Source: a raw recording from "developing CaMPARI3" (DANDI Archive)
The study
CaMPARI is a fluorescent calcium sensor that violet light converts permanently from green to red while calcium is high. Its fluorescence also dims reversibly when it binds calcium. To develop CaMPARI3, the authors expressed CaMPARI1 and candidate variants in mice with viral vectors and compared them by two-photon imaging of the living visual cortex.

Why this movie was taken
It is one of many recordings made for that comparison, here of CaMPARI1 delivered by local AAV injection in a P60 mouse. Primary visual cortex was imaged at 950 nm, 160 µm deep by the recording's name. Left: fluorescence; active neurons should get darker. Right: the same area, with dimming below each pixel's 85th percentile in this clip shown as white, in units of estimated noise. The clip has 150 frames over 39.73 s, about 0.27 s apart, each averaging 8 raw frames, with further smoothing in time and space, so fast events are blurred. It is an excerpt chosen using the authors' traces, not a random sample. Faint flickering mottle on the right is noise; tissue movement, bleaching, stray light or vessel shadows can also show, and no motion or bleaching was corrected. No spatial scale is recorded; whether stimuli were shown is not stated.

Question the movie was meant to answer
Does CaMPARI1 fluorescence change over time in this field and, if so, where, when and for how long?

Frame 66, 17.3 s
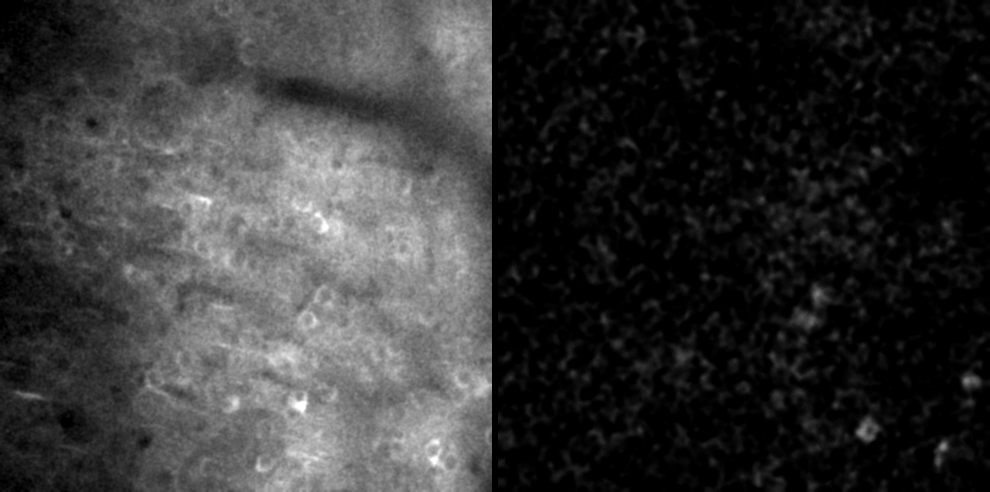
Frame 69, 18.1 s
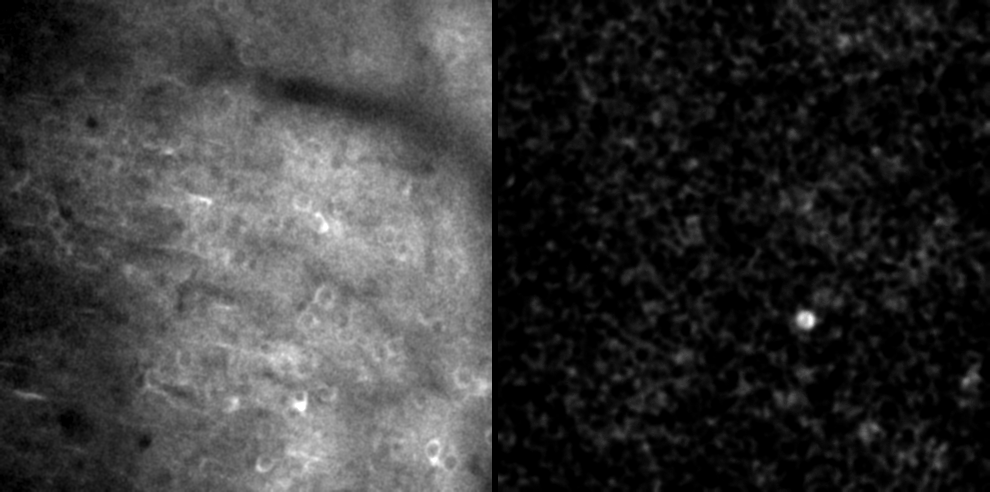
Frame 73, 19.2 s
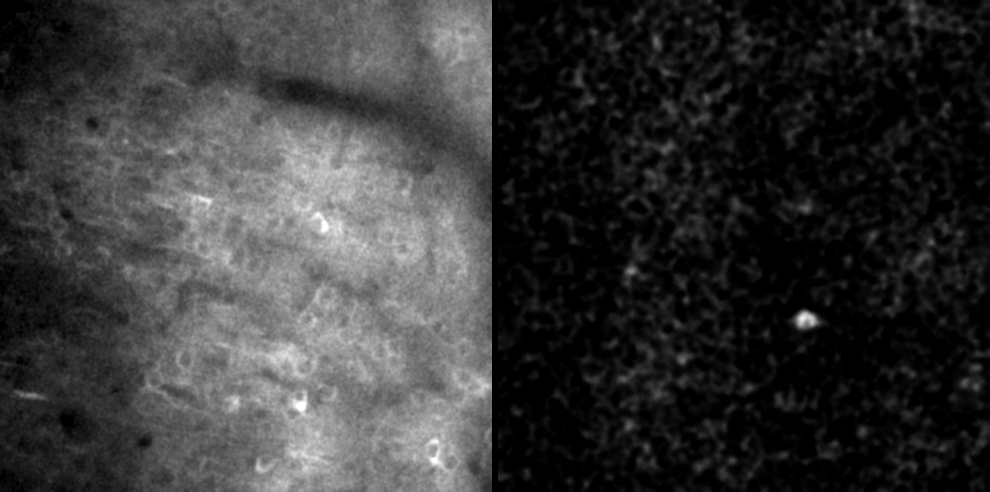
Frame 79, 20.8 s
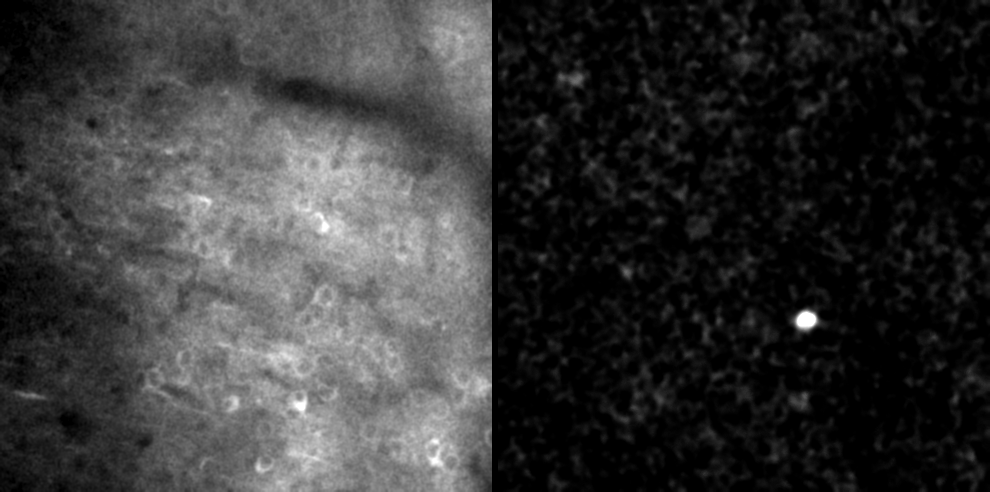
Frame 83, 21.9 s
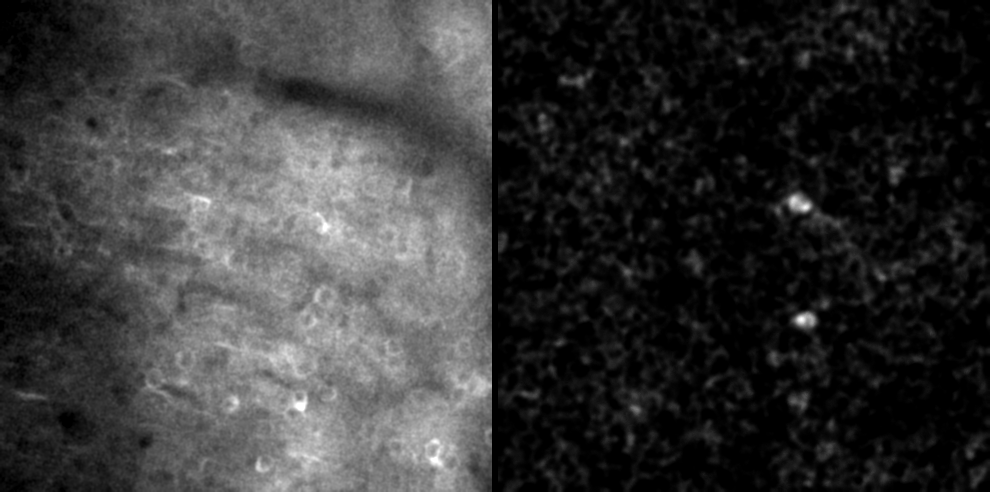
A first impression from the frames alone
A single soma dims in two steps to about 21% and fully recovers while its touching neighbour stays steady. The loss reaches about 12% by 18.1 s, holds for a second, then deepens sharply to about 21% by 20.3 s and is gone by about 25.3 s with the ring back in place. Slow sensor unbinding can prolong a loss but cannot produce a second fall, so renewed calcium entry is likelier. The response is ring-like at 18.1 s and on recovery, but filled at the peak. This could be saturation of the display or nuclear calcium joining the cytoplasmic rise. It is the clearest evidence in the clip that CaMPARI1 dimming can resolve successive bouts in one cell.

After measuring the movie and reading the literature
One visual-cortex cell dims in two steps
One mouse visual-cortex neuron darkened by about 13%, paused for about a second, darkened further to about 21% and recovered, which most likely means that calcium entry resumed or grew during one response.

A neuron in mouse visual cortex, labelled with a sensor that darkens as calcium rises, loses fluorescence in two stages and then recovers. This is one event in one cell. Whole-cell fluorescence falls 13% by 18.1 s, pauses for about a second, reaches 21% at 20.3 s and is 90% recovered by 25.1 s. All four ring sectors show both stages, nothing moved by more than 0.15 px, and the loss is confined to the soma.

What could not be settled comes first. The unsmoothed recording and spike data needed to prove two bouts were unavailable. One uninterrupted input that grows stronger at about 19.6 s fits nearly as well as two separate events (rms 9.4 against 8.8). The first reader's 'successive bouts' is therefore only one of two readings. Both need further calcium entry, which is the part supported: a flexible single peak fits with twice the squared error of two events, and 0 of 150 single-peak simulations matched that, although those simulations used simplified fits. My first comparison, with a plain rise-and-decay, gave 9.8-fold and overstated the case.

Three details need correcting. The neighbour does not touch the cell. The rebound between stages is only about 12 counts after neuropil subtraction, so it is a pause. The 'filled' peak is display saturation, 100% of centre pixels against none at the first stage; centre and ring fall by similar fractions at both stages, although the centre's share of the absolute loss rises somewhat. Nuclear calcium is untested.

The likely setting is a visual response, but that is inference. Field brightness cycles near 12 s with a shared phase across six movies (p = 0.004, or 0.033 after a period search), and related studies used 4 s gratings plus 8 s grey. Against it, no stimulus is recorded, the recording length suits 8 s cycles better, and the target barely dims in the cycles before and after.

Elsewhere, no dip in five other movies is as clear, but some pause occurs in 10 of 31 dips of at least 8%, mostly small ones near noise. Smoothing should not create a second fall, though it may hide a deeper rebound; the excerpt was chosen for its clearest dip, so frequency is unknown.

Reversible visual dimming of CaMPARI1 in single neurons is published in PMC9871923, whose example traces I could not view. What remains new is one example of a stepped fall. The recovery constant, 1.5-2.6 s depending on the model, does not establish faster kinetics than the purified protein's 3.4 s.

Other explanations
One continuous input that intensifies: not excluded, about 38%.

One smooth transient or slow unbinding alone: disfavoured, 0 of 150 surrogates reach the observed ratio. About 5%. A single constant input with first-order sensor kinetics fits 4.3 times worse.

Shift of this cell: disfavoured by at most 0.15 px motion, the ring staying in place and intact neighbours, about 2%.

A second, out-of-focus cell supplying one step: disfavoured because the ring's own contrast falls at both steps (1.01, 0.56, 0.24), about 3%.

Field-wide dimming: about 2.5% at the first step; both steps survive neuropil subtraction, about 2%.

Nuclear calcium joining at the peak: not supported. Fractional fall at step 1 is 12% in the centre and 14-15% in the ring; at the peak 21% and 21-23%. Against this reading, the absolute centre-to-ring ratio does rise, 0.64 to 0.74 to 0.81, and the centre lags by 0.15 s; the lag lies within sector scatter of -0.15 to +0.20 s. So nuclear entry is untested, not excluded.

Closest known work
Nearest: PMC9871923 (opened). CaMPARI1 versus CaMPARI2 in mouse V1, 950 nm, 30 Hz, 512x512, about 300 um field, 8 grating directions, 4 s grating with 4 or 8 s grey; the Figure 4A caption describes example CaMPARI1 traces from tuned cells; median peak response about -0.105. Same: reversible dimming of single V1 neurons with this sensor. Differs: no two-step fall is described in the passages read. The figure could not be viewed and may contain similar traces. What is left as new is one example of a stepped fall.

PMC6202339 (passages): purified CaMPARI1 k_off 0.29 per s, CaMPARI2 1.43 per s; calls CaMPARI1 kinetics slow. No two-step event in the passages read.

PMC10570384 (passages): CaMPARI2, 4 s grating and 8 s grey; mentions dynamic recording. No such event in the passages read.

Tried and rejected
Shot noise: 4 of 4 sectors and 2 of 2 half-pixel sets agree. Plain single event: rejected, but the first ratio of 9.8 overstated the case, since a flexible single peak cuts it to 2.0. Constant single input: 4.3 times worse. Motion and focus: checks. Field dimming: survives neuropil subtraction. Late nuclear filling: display saturation. An 8 s cycle: fit 0.01. Uniqueness: rejected in the loose sense, 10 of 31 dips of at least 8% show some pause. Two separate bouts against one growing input: could not be separated.

Data handling: averaging 8 frames and 0.4 s smoothing blur and merge events but, being positive filters, should not add a second fall to a single smooth one; the models were smoothed to match. They may have hidden a deeper rebound. The right panel's 85th-percentile baseline and ceiling created the filled look but not the raw-signal steps. Single-plane imaging mixes in out-of-focus light. The excerpt was chosen for the clearest dip, so frequency in the recording cannot be estimated.

